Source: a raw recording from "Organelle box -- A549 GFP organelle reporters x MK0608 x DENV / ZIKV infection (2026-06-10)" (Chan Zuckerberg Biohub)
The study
Live A549 human lung adenocarcinoma cells carrying a GFP organelle marker and an mCherry virus reporter are filmed with or without dengue or Zika virus, and with MK-0608, an inhibitor of viral genome replication, or its solvent DMSO.

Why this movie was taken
It is one field of the dengue plus 30 µM MK-0608 arm; other wells with this marker are dengue with DMSO and uninfected with either treatment. Top left: GFP-G3BP1, a stress granule marker. Top right: label-free phase, one plane. Bottom left: mCherry pAL40, a dengue infection sensor; from general knowledge, not the record, such sensors are anchored in the endoplasmic reticulum and move into the nucleus once the viral protease cuts them. Bottom right: merge, GFP green, mCherry magenta. Spinning-disk confocal, 0.352 µm per pixel, four frames at 0, 6, 12 and 18 h after the first. Filming began a few hours after virus was added; exact delay and dose are not given. GFP is a maximum projection that may miss part of the cell depth; gamma is 0.7, bright parts can saturate, and bleaching, drift and focus are uncorrected. Cells can move, divide or detach unseen between frames.

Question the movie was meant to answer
With virus and MK-0608 present, do the distributions of the dengue sensor and of G3BP1, and the cells' appearance, change over 18 h, and in which cells?

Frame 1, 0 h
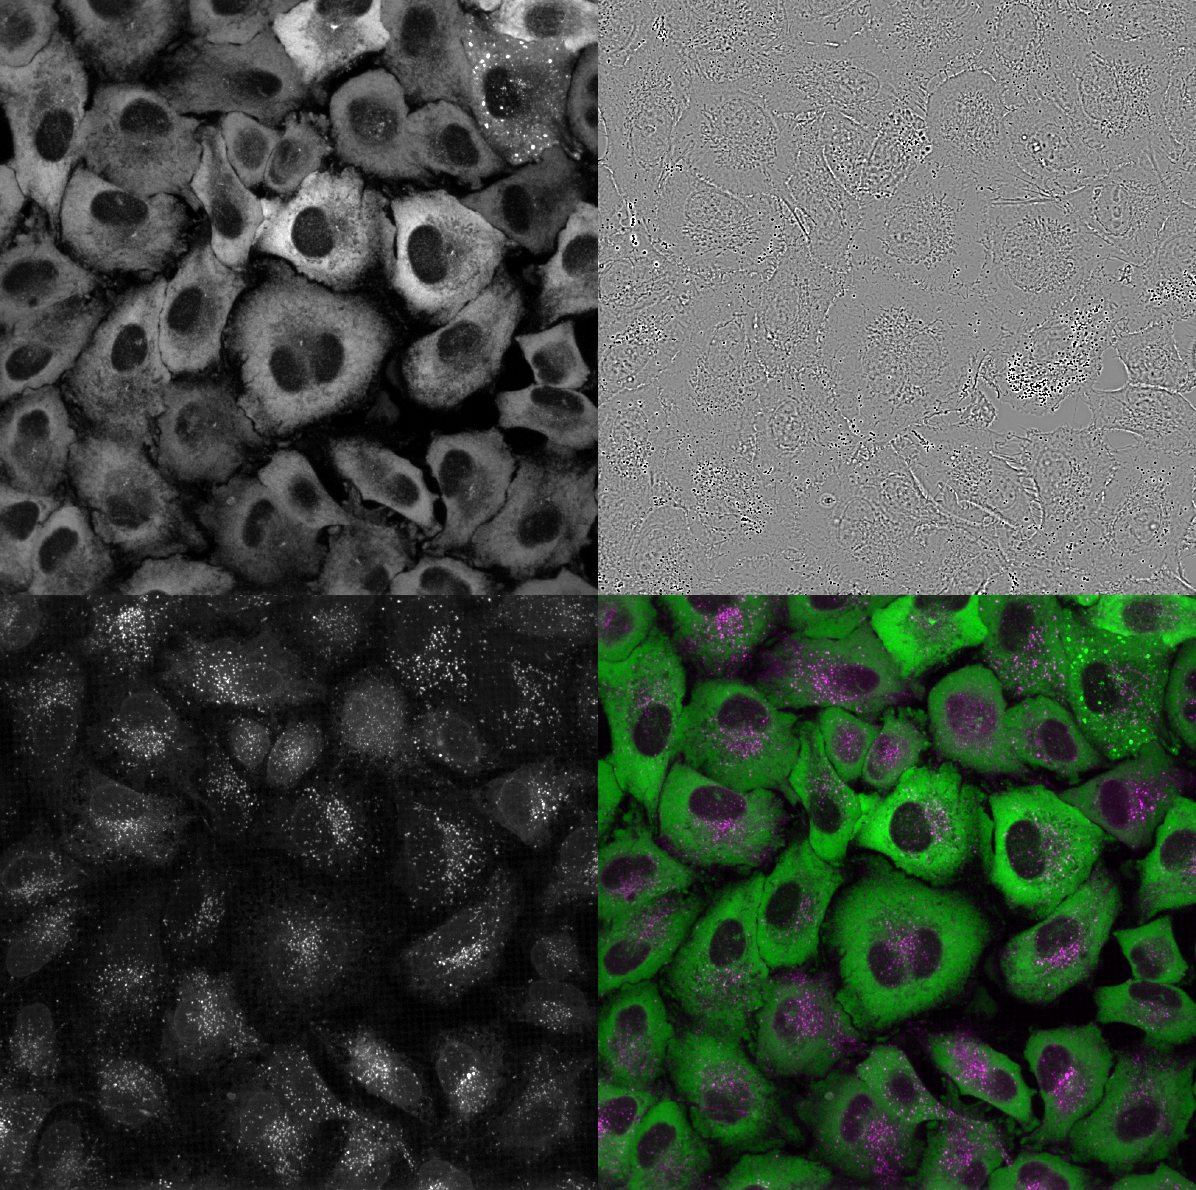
These A549 cells carry two reporters for two sides of an infection. GFP-G3BP1 normally stays dispersed in the cytoplasm; when translation initiation stalls, G3BP1 binds the released mRNA and condenses with it into stress granules. The pAL40 sensor should sit on the ER until dengue's NS2B-NS3 protease cuts it, freeing mCherry to enter the nucleus. MK-0608, a nucleoside analogue, is known to block the viral polymerase rather than entry (PMC4862633), so incoming genomes could still be translated, but little protease should build up. The test is whether sensor and G3BP1 stay put.

At this first time point the population looks largely unstressed: G3BP1 fills the cytoplasm smoothly and is kept out of the nuclei, including both nuclei of one large binucleate cell. One cell near the upper edge is the exception, with many bright G3BP1 foci resembling stress granules. Its nucleus holds little sensor, and brighter neighbours remain diffuse, so neither sensor cleavage nor high expression alone readily explains it.

The sensor is still intact in most cells: a faint reticular haze and thin rims around many nuclei mark the ER and nuclear envelope. The brightest signal is in puncta beside the nucleus, probably mCherry accumulating in lysosomes. A few cells, including two small adjoining ones, look hazy over the nucleus as well. Uninfected wells show the same faint haze, so it is most likely baseline signal or thicker cytoplasm rather than early cleavage. The cells are spread and attached.

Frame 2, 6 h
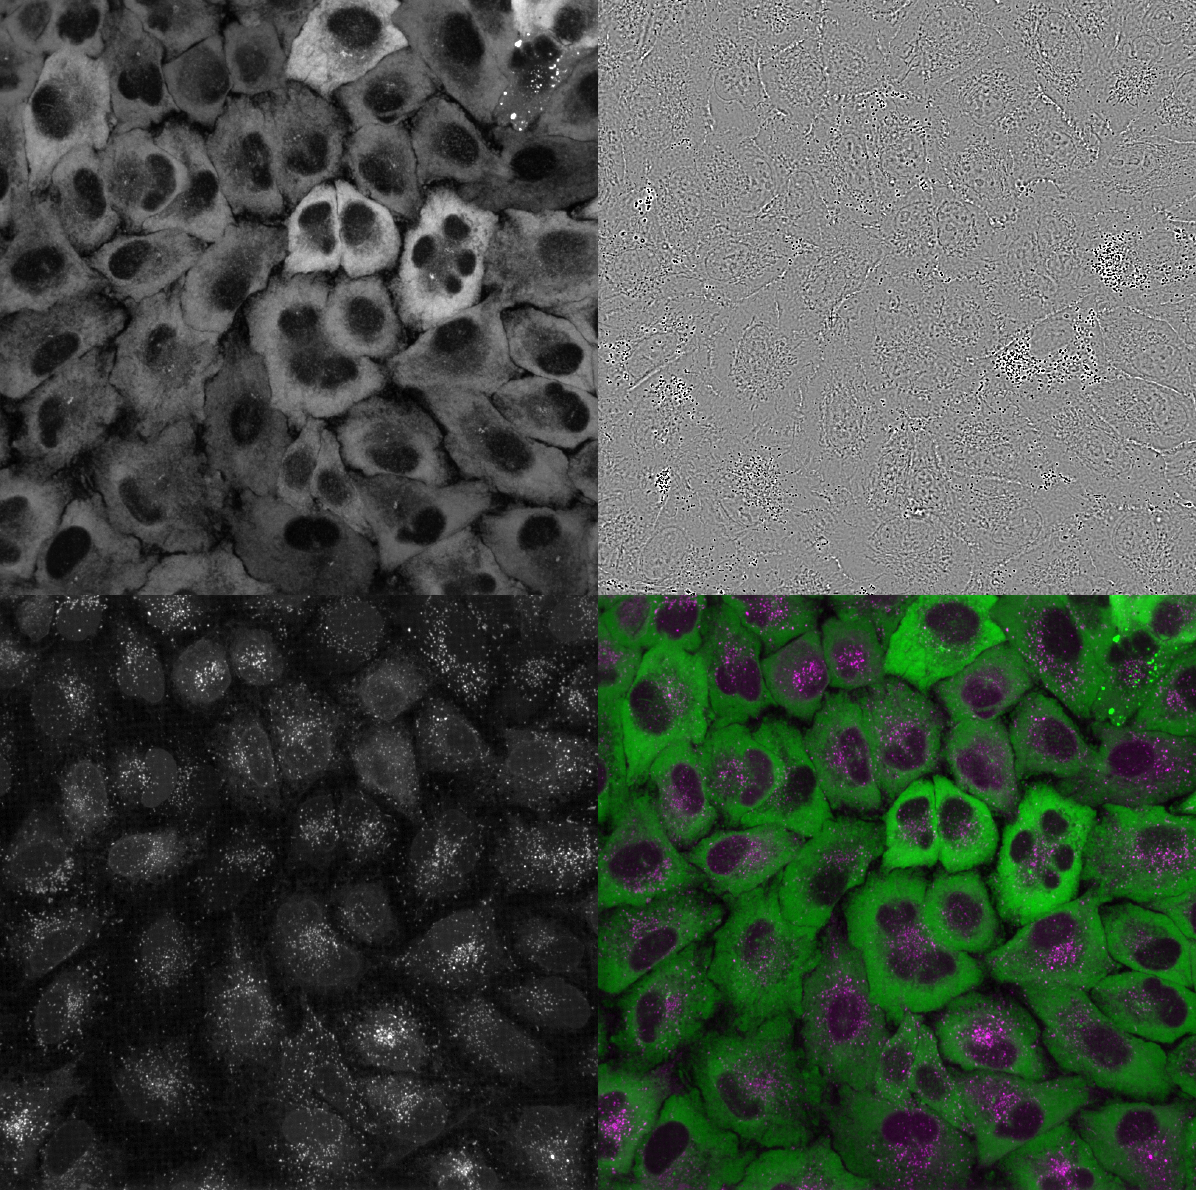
The cells have kept cycling, and some divisions appear to have gone wrong, while G3BP1 stays dispersed in nearly all of them. The bright G3BP1 cell above the large binucleate cell has probably divided, since two equally bright cells now abut there, one with a nucleus already in two parts. Its bright neighbour now holds about four separate nuclear compartments, as expected if chromosomes missegregated and cytokinesis failed. The binucleate cell now has several nuclear lobes and a smaller cell beside it, perhaps after an abnormal division. Lobed nuclei appear elsewhere too, but uninfected cells with solvent alone carry many already when filming starts, so this A549 line makes them without virus or drug.

The stressed cell near the upper edge apparently survives with fewer, larger G3BP1 foci and a lobed nucleus, suggesting that granules fused or some dissolved. No comparable stress has spread to its neighbours.

The sensor remains mostly in perinuclear puncta and on the ER. Average nuclear mCherry has barely risen and still matches uninfected wells, so the population shows no clear cleavage yet. A few cells differ: one to the left of the bright pair has an evenly filled nucleus while its cytoplasm has lost the ER haze, as expected if cutting has just begun there. In the dengue well without MK-0608, about half the nuclei have already filled by now, so the drug is probably holding protease back.

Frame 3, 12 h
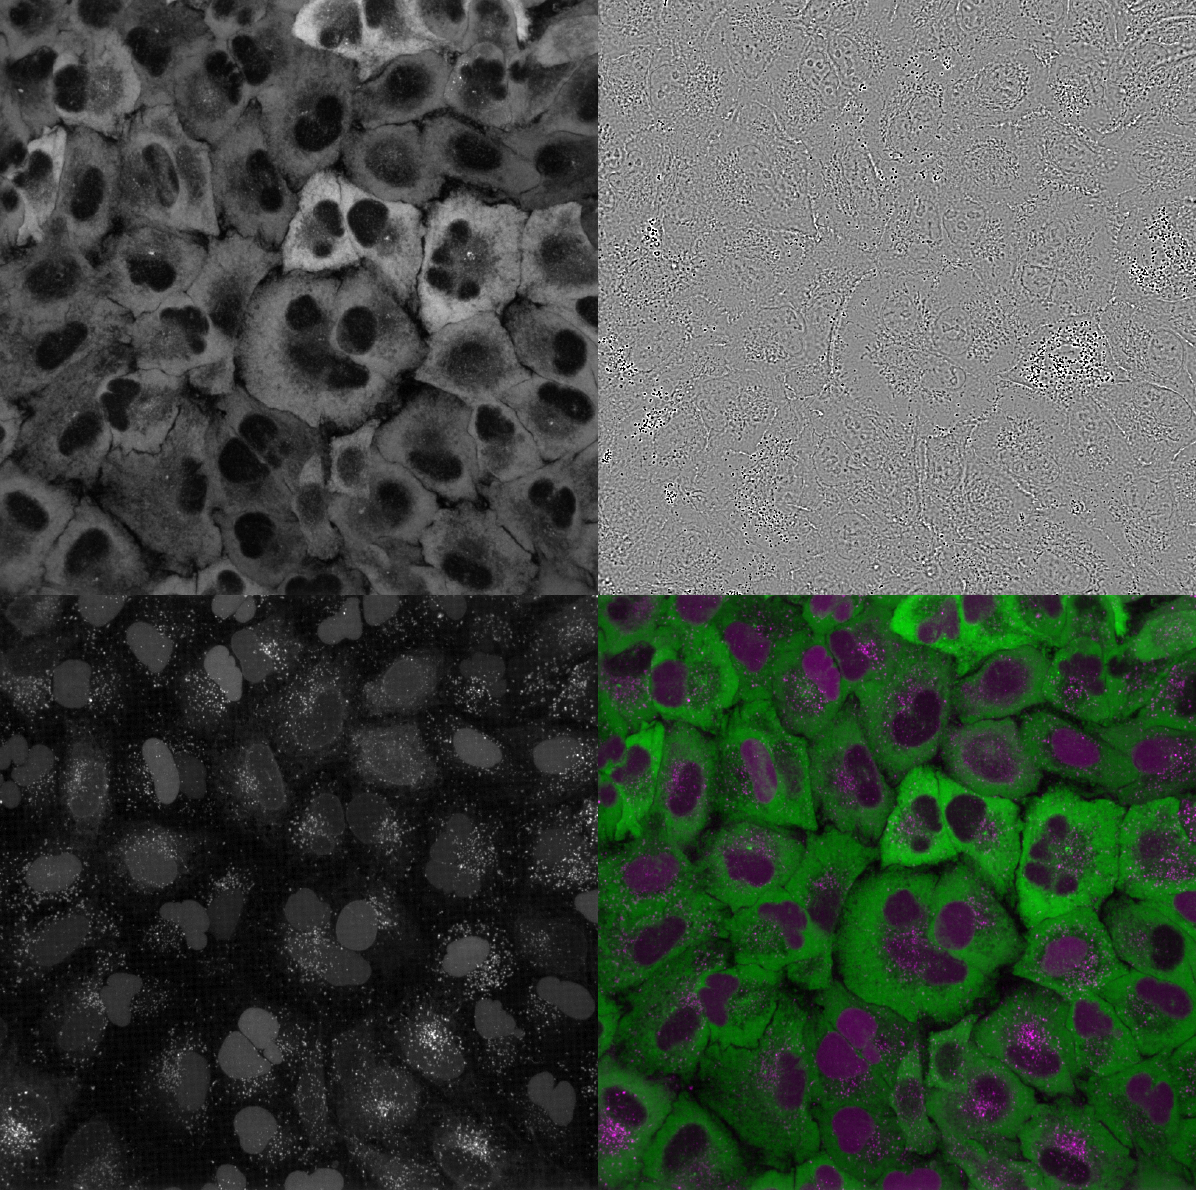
The sensor's mCherry has now moved into the nuclei of roughly half the cells, the largest change so far. It fills them evenly, including the lobed nuclei, and those cells lose the reticular ER haze, while perinuclear puncta remain: the ER pool is being spent as the nucleus fills. The small cell beside the giant one keeps a single nucleus that has become about 1.5 times as bright as the giant's lobes. Uninfected cells filmed alongside, with or without MK-0608, keep nuclear mCherry low at this time, so neither slow leakage nor the drug explains the move. Protease cutting is the best reading, which means viral protein is being made despite MK-0608. The block is late or partial rather than absent: without the drug, most nuclei in a dengue field are already filled, and more brightly. Response is uneven: the bright G3BP1 pair stays comparatively dim.

G3BP1 remains dispersed. The strong foci near the upper edge are gone; a cell there with a lobed nucleus and a few faint foci is probably the same one, so its granules have largely dissolved, although a cell moving away cannot be excluded. Flaviviruses are known to limit stress granules (PMC6613768), so diffuse G3BP1 does not exclude infection. In the dengue well without drug, however, a few cells already show foci.

The four-compartment cell persists, and one of the bright pair still has a nucleus in two parts. Most cells remain spread, so nuclear abnormality has not caused widespread death.

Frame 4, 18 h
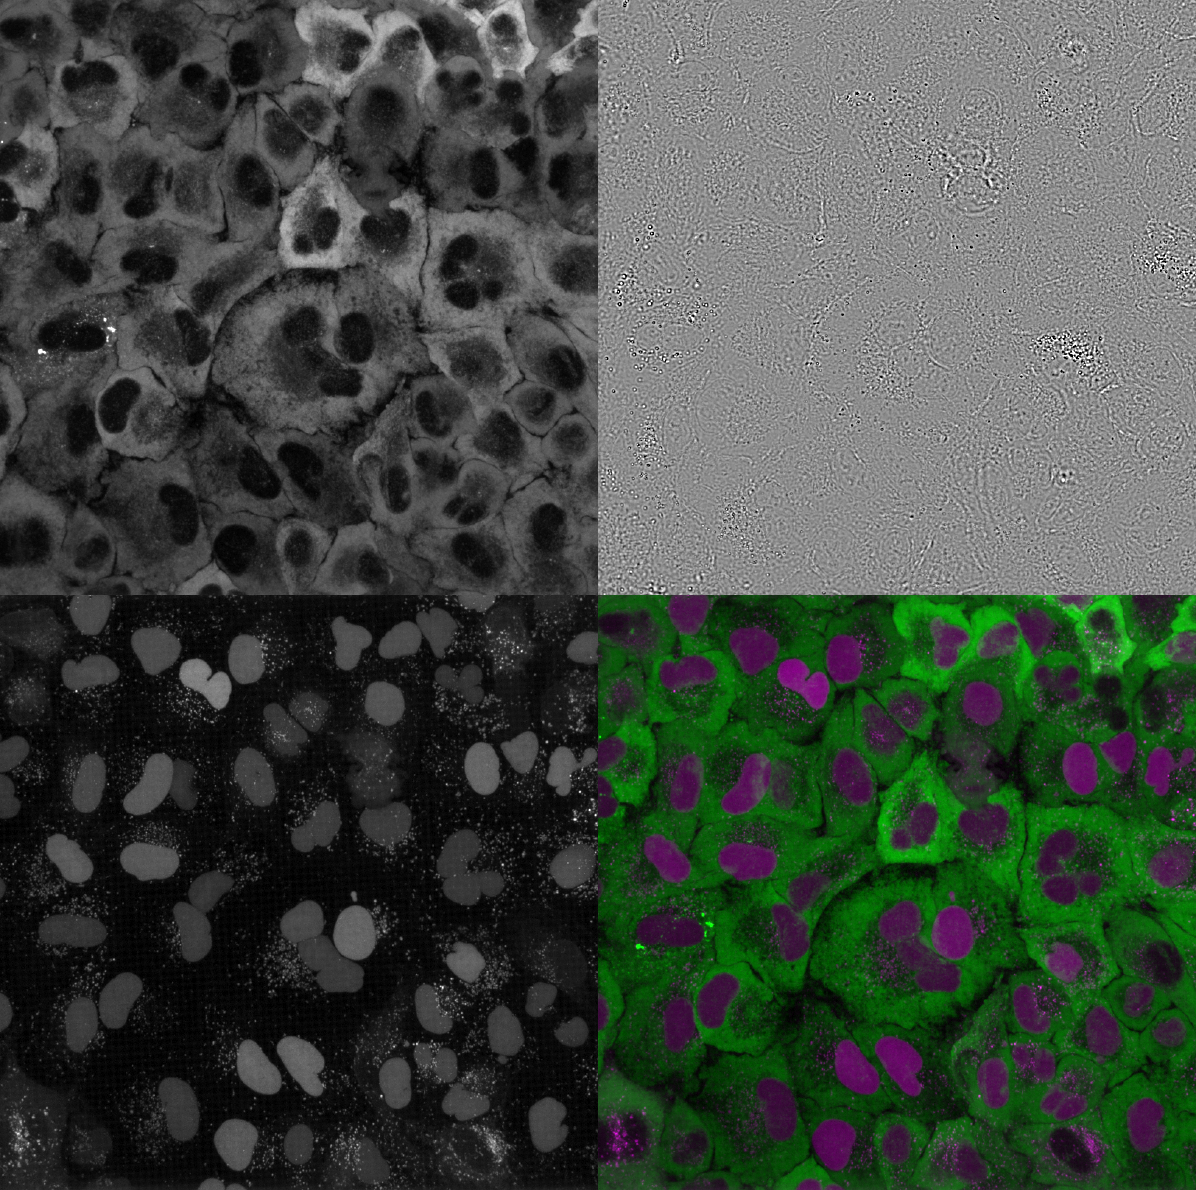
Most A549 cells, about four in five, now hold sensor mCherry in the nucleus, including slower ones such as the bright G3BP1 pair. Typical nuclear brightness has risen by about 60% since 12 h, and the ER haze has drained from the filled cells. Uninfected wells, with or without MK-0608, still show no such filling, so the rise depends on virus and most simply reports protease. It lags the dengue well without drug by roughly 6 h. MK-0608's reported half-effective dose against flaviviruses, dengue included, is about 5 to 15 µM (PMC4862633), so incomplete inhibition at 30 µM is plausible. A few cells, mainly near the field's edges, keep ER haze and bright puncta around a darker nucleus, so they have cut little or none. Puncta look sparser overall, though they persist around filled nuclei in the well without drug, so their loss need not follow from cleavage.

One cell left of the giant cell has condensed G3BP1 into bright foci at both ends of its nucleus, probably stress granules, and a cell cut by the field's edge holds two small ones. Neighbours with equal or more nuclear mCherry remain diffuse, so sensor relocation alone does not predict stress. Without the drug, many cells have foci by now.

An hourglass-shaped cell above the bright pair is most likely dividing: G3BP1 and mCherry spread through its whole body with no nucleus excluded, and a dark bar resembles condensed chromosomes. Clusters of small cells suggest continued division, and most of the layer stays attached.

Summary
These A549 cells were to show, in two ways, how far dengue progressed with its polymerase blocked. The pAL40 sensor should release mCherry into the nucleus when viral protease cuts it, and G3BP1 should condense into granules when translation stalls. At 0 h the sensor lay on the ER and in perinuclear puncta, probably lysosomal, and G3BP1 was diffuse except in one cell near the upper edge. By 6 h nuclear mCherry was still at the uninfected level apart from a few cells, the stressed cell had fewer, larger foci, and abnormal divisions were appearing. By 12 h mCherry filled about half the nuclei and the strong foci were gone. By 18 h about four in five nuclei held mCherry, filled cells had lost their ER haze, and a different cell, left of the giant one, carried G3BP1 foci. Most cells stayed attached and kept dividing; an hourglass-shaped cell above the bright pair was most likely in division. Uninfected cells showed no such relocation, so viral protease is the best explanation, made from incoming genomes, from replication that escaped the drug, or both.

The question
The movie answers the first part clearly. The sensor shifts from ER and puncta (0 and 6 h) to about half the nuclei (12 h) and about four in five (18 h), with a few dark nuclei remaining mainly near the field's edges. G3BP1 stays diffuse in almost all cells; clear foci appear in one cell at 0 and 6 h and another at 18 h. The comparison wells supply what the movie lacks. Uninfected cells with MK-0608 or DMSO keep low nuclear mCherry for 18 h, so relocation needs virus. In a dengue field with DMSO, about half the nuclei fill by 6 h and more than four in five by 12 h, and many cells have G3BP1 foci by 18 h. MK-0608 therefore appears to delay cutting by roughly 6 h without stopping it. The rarity of foci under drug may be largely the same delay, since the DMSO field also had only a few cells with foci at 12 h. Few fields and one well per arm were compared, so the size of the delay is provisional.

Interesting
1. At 18 h the few cells with dark nuclei keep both ER haze and bright puncta, while filled cells have lost the haze. They may be uninfected, late, or better protected by the drug. The pattern is clear, its cause uncertain. Puncta thin out here but not in the DMSO dengue field, so focus or lysosomal turnover may contribute. Staining for NS3, double-stranded RNA and LAMP1 after filming would separate these.

2. Lobed and multiple nuclei are common, and the four-compartment cell survives from 6 to 18 h. Uninfected cells with DMSO show similar nuclei from the start of filming, so neither virus nor drug is needed and instability of this line is likely; imaging light could add to it. Filming labelled chromatin every few minutes, plus an unilluminated control, would show how they form.

3. The small cell beside the giant one keeps a brighter nucleus than the giant's lobes, about 1.5 times at 12 h and 1.6 to 2.2 times at 18 h, although their boundary becomes harder to trace. They probably remain separate, since free mCherry would tend to equalise in shared cytoplasm; unequal nuclear import is an alternative. A membrane label or photobleaching one nucleus would test this.

